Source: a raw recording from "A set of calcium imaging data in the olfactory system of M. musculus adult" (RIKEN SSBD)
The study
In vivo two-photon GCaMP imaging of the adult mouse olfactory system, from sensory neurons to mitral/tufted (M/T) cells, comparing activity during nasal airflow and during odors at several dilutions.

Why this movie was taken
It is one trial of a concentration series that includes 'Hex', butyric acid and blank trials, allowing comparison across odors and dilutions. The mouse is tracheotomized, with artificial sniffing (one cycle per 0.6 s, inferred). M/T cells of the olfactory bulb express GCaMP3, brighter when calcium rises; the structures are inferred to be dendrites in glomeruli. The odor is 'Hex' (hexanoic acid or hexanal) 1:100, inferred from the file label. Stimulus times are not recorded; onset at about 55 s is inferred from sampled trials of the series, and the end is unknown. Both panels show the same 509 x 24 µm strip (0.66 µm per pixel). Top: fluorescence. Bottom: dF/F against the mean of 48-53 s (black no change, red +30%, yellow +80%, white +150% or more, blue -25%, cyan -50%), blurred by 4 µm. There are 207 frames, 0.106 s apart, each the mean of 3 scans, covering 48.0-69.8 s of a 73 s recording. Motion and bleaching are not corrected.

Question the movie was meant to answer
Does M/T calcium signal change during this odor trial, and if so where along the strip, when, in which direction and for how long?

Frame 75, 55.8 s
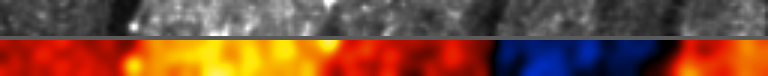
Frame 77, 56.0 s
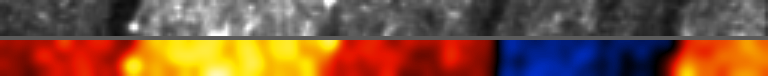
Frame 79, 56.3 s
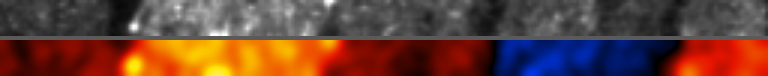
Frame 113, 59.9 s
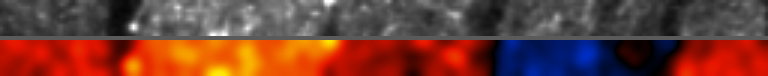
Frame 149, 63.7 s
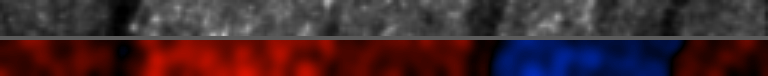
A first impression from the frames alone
Lower mean calcium and loss of airflow rhythm come apart in the suppressed glomerulus. Seen: during odor it sits nearly flat at 10-16% below its mean, close to its own resting trough (10-13% low), as if the airflow peaks had been clipped off. From about 61.8 s it pulses again at roughly half the resting swing (troughs 18-20% low, crests 5-12% low), yet its average level hardly changes. Post-odor troughs are thus deeper than the level during odor. Inference: two processes may act here, a slow depression of tonic calcium that persists and a fast block of sniff-locked input that lasts only while odor is present (for example shunting or presynaptic inhibition, or receptor block). Scattered light from excited neighbors could instead fill the troughs during odor, and bleaching or drift could deepen the late level.

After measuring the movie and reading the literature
Sniff rhythm returns before average calcium does
In one mouse, one smell-processing unit dims and nearly stops pulsing with each puff of air while a hexanal- or hexanoic-acid-like odor is present, and in all 3 of 3 trials with that odor the pulsing began to return before the average brightness did.

In this mouse one glomerulus pulses strongly with each puff of odorless air. Hex at 1:100 dims it and nearly stops the pulse: cycle mean falls from about -1 to -13% and amplitude from 9.5 to 0.7%, and afterwards the amplitude returns to about 5% while the mean stays at -13 to -15%. The first reader's observation is confirmed.

The two-process reading is only partly supported, and the tests against it come first. The glomerulus was already dimming by 1.6% per second before odor. Removing half of that trend closes the late gap between mean and rhythm at 1:100; removing the whole, smaller trend closes it at 1:300. Troughs that stay deeper than the odor level occur in 1 of 3 Hex trials. The blank dips too little to serve as a null for recovery. A lasting slow depression is therefore not established, and the apparent dose trend rests on three trials in fixed order.

What survives is the order of recovery. In 3 of 3 Hex trials the rhythm leads: over 61.6-62.8 s the swing has regained 0.54, 0.27 and 0.49 of its loss at 1:100, 1:300 and 1:8100, the mean only -0.06, -0.19 and 0.17. This is too fast for the measured drift. Light from excited neighbors does brighten nearby gaps, but the early lead remains when that light is subtracted at a coefficient of 0.35 or 1.0 in all three trials. The coefficient itself is poorly determined. Indicator decay could explain some of the lag, best at 1:8100, and was not modelled.

Two other glomeruli are still excited at the first return in 3 of 3 trials, which argues against inhibition driven equally by all excited neighbors. Inhibition tied to one glomerulus and odor block at the receptors remain open; neither was tested.

Could processing have made it? Motion and clipping are negligible. Both panels, with different scaling, give the same late recovery fractions. Averaging three scans gives about 5.6 frames per cycle, enough for swing, though it blunts peaks similarly before and after odor. The unsubtracted offset shrinks bottom-panel percentages but not recovery ratios. The 48-53 s reference and the excerpt cut at 69.8 s do matter: drift enters through the first, and full recovery may lie beyond the second.

The nearest paper opened, PMC8059884, already shows suppressed glomeruli and separable tonic and breathing-locked signals. What is left is the recovery order, in one glomerulus of one mouse. The likely source, Iwata 2017, could not be read and may plot these traces.

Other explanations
1. Slow drift specific to S: about 35% as the main cause of the late low mean at 1:100. For: S falls before odor; drift tests above. Against: cannot produce the early lead.

2. Neighbor or out-of-focus light: likely contributor, about 20% as main cause. For: gaps brighten; adjoining S2 is shallower near excited R during odor and uniform afterwards. At 1:100, late recoveries meet at a coefficient of 1.25. Against: early lead persists at coefficients 0.35 and 1.0 in 3 of 3; residual rhythm is smallest near 0.25 at 1:100.

3. Indicator decay with a single process: about 25% for the early lag at 1:8100, where mean recovers over 2-3 s. Less fitting at 1:100, where the mean still falls over 62.2-63.4 s although it dropped to its floor within about 1 s at onset. Not fitted.

4. Valve or airflow change: the blank dips (mean -9%, swing 33 to 27%) from 55 to 61 s and overshoots. Contributes, but does not abolish the rhythm in 1 of 1 blank.

5. Inhibition from all excited neighbors: weakened. At first return (61.6 s cycle) M and R remain at +46/+80, +43/+87 and +23/+59% in the three Hex trials. A link to L is suggested at 1:100, where L's fall and the jump in swing coincide; at 1:300 and 1:8100 the swing returns gradually after L falls, so a link is unproven. Peripheral block is equally open.

6. Motion, focus, clipping: not supported. Focus along depth cannot be tested directly.

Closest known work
NEAREST OPENED: PMC8059884 (passages). Same: odor-suppressed M/T calcium, nearly always with suppressed glutamate input; tonic and breathing-locked components can separate; tonic part can grow with concentration. Differs: the passages read describe responses during odor, mostly increases. Left as new: the order of recovery (rhythm before mean) in a suppressed, airflow-driven glomerulus, 1 glomerulus, 3 trials.

PMC6597857 (passages): suppressed M/T cells under artificial inhalation; no recovery comparison read.
PMC11908152 (passages): suppressed M/T glomeruli, concentration dependent, awake; mean and sniff rhythm not split in passages read.
PMC13116878 (passages): basal glomerular activity depends on airflow.
PMC7335155 (abstract only): antagonism in sensory neurons, a possible peripheral cause.
PMC4585128 (abstract only): habituation after long odor from reduced peripheral input.
PMC6474342: not in the open collection.

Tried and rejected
- Persistent slow depression as established: rejected as unproven; drift removal closes the late gap at 1:100 and 1:300. My earlier statement that detrending spares 1:300 was wrong.
- Return 'within one cycle' as a general rule: large jump at 1:100 only; gradual in the other two.
- Deeper post-odor troughs as a rule: 1 of 3.
- S2 as an independent second case: same direction in 3 of 3 (late gaps 1.64, 0.51, 0.15) but not counted, since it adjoins S and is more exposed to R's light.
- Blank as a null for recovery: too small a dip, CI spans zero.
- Fixing the contamination coefficient by regression: unstable when a resting-rhythm term is added.
- A last literature search was refused.

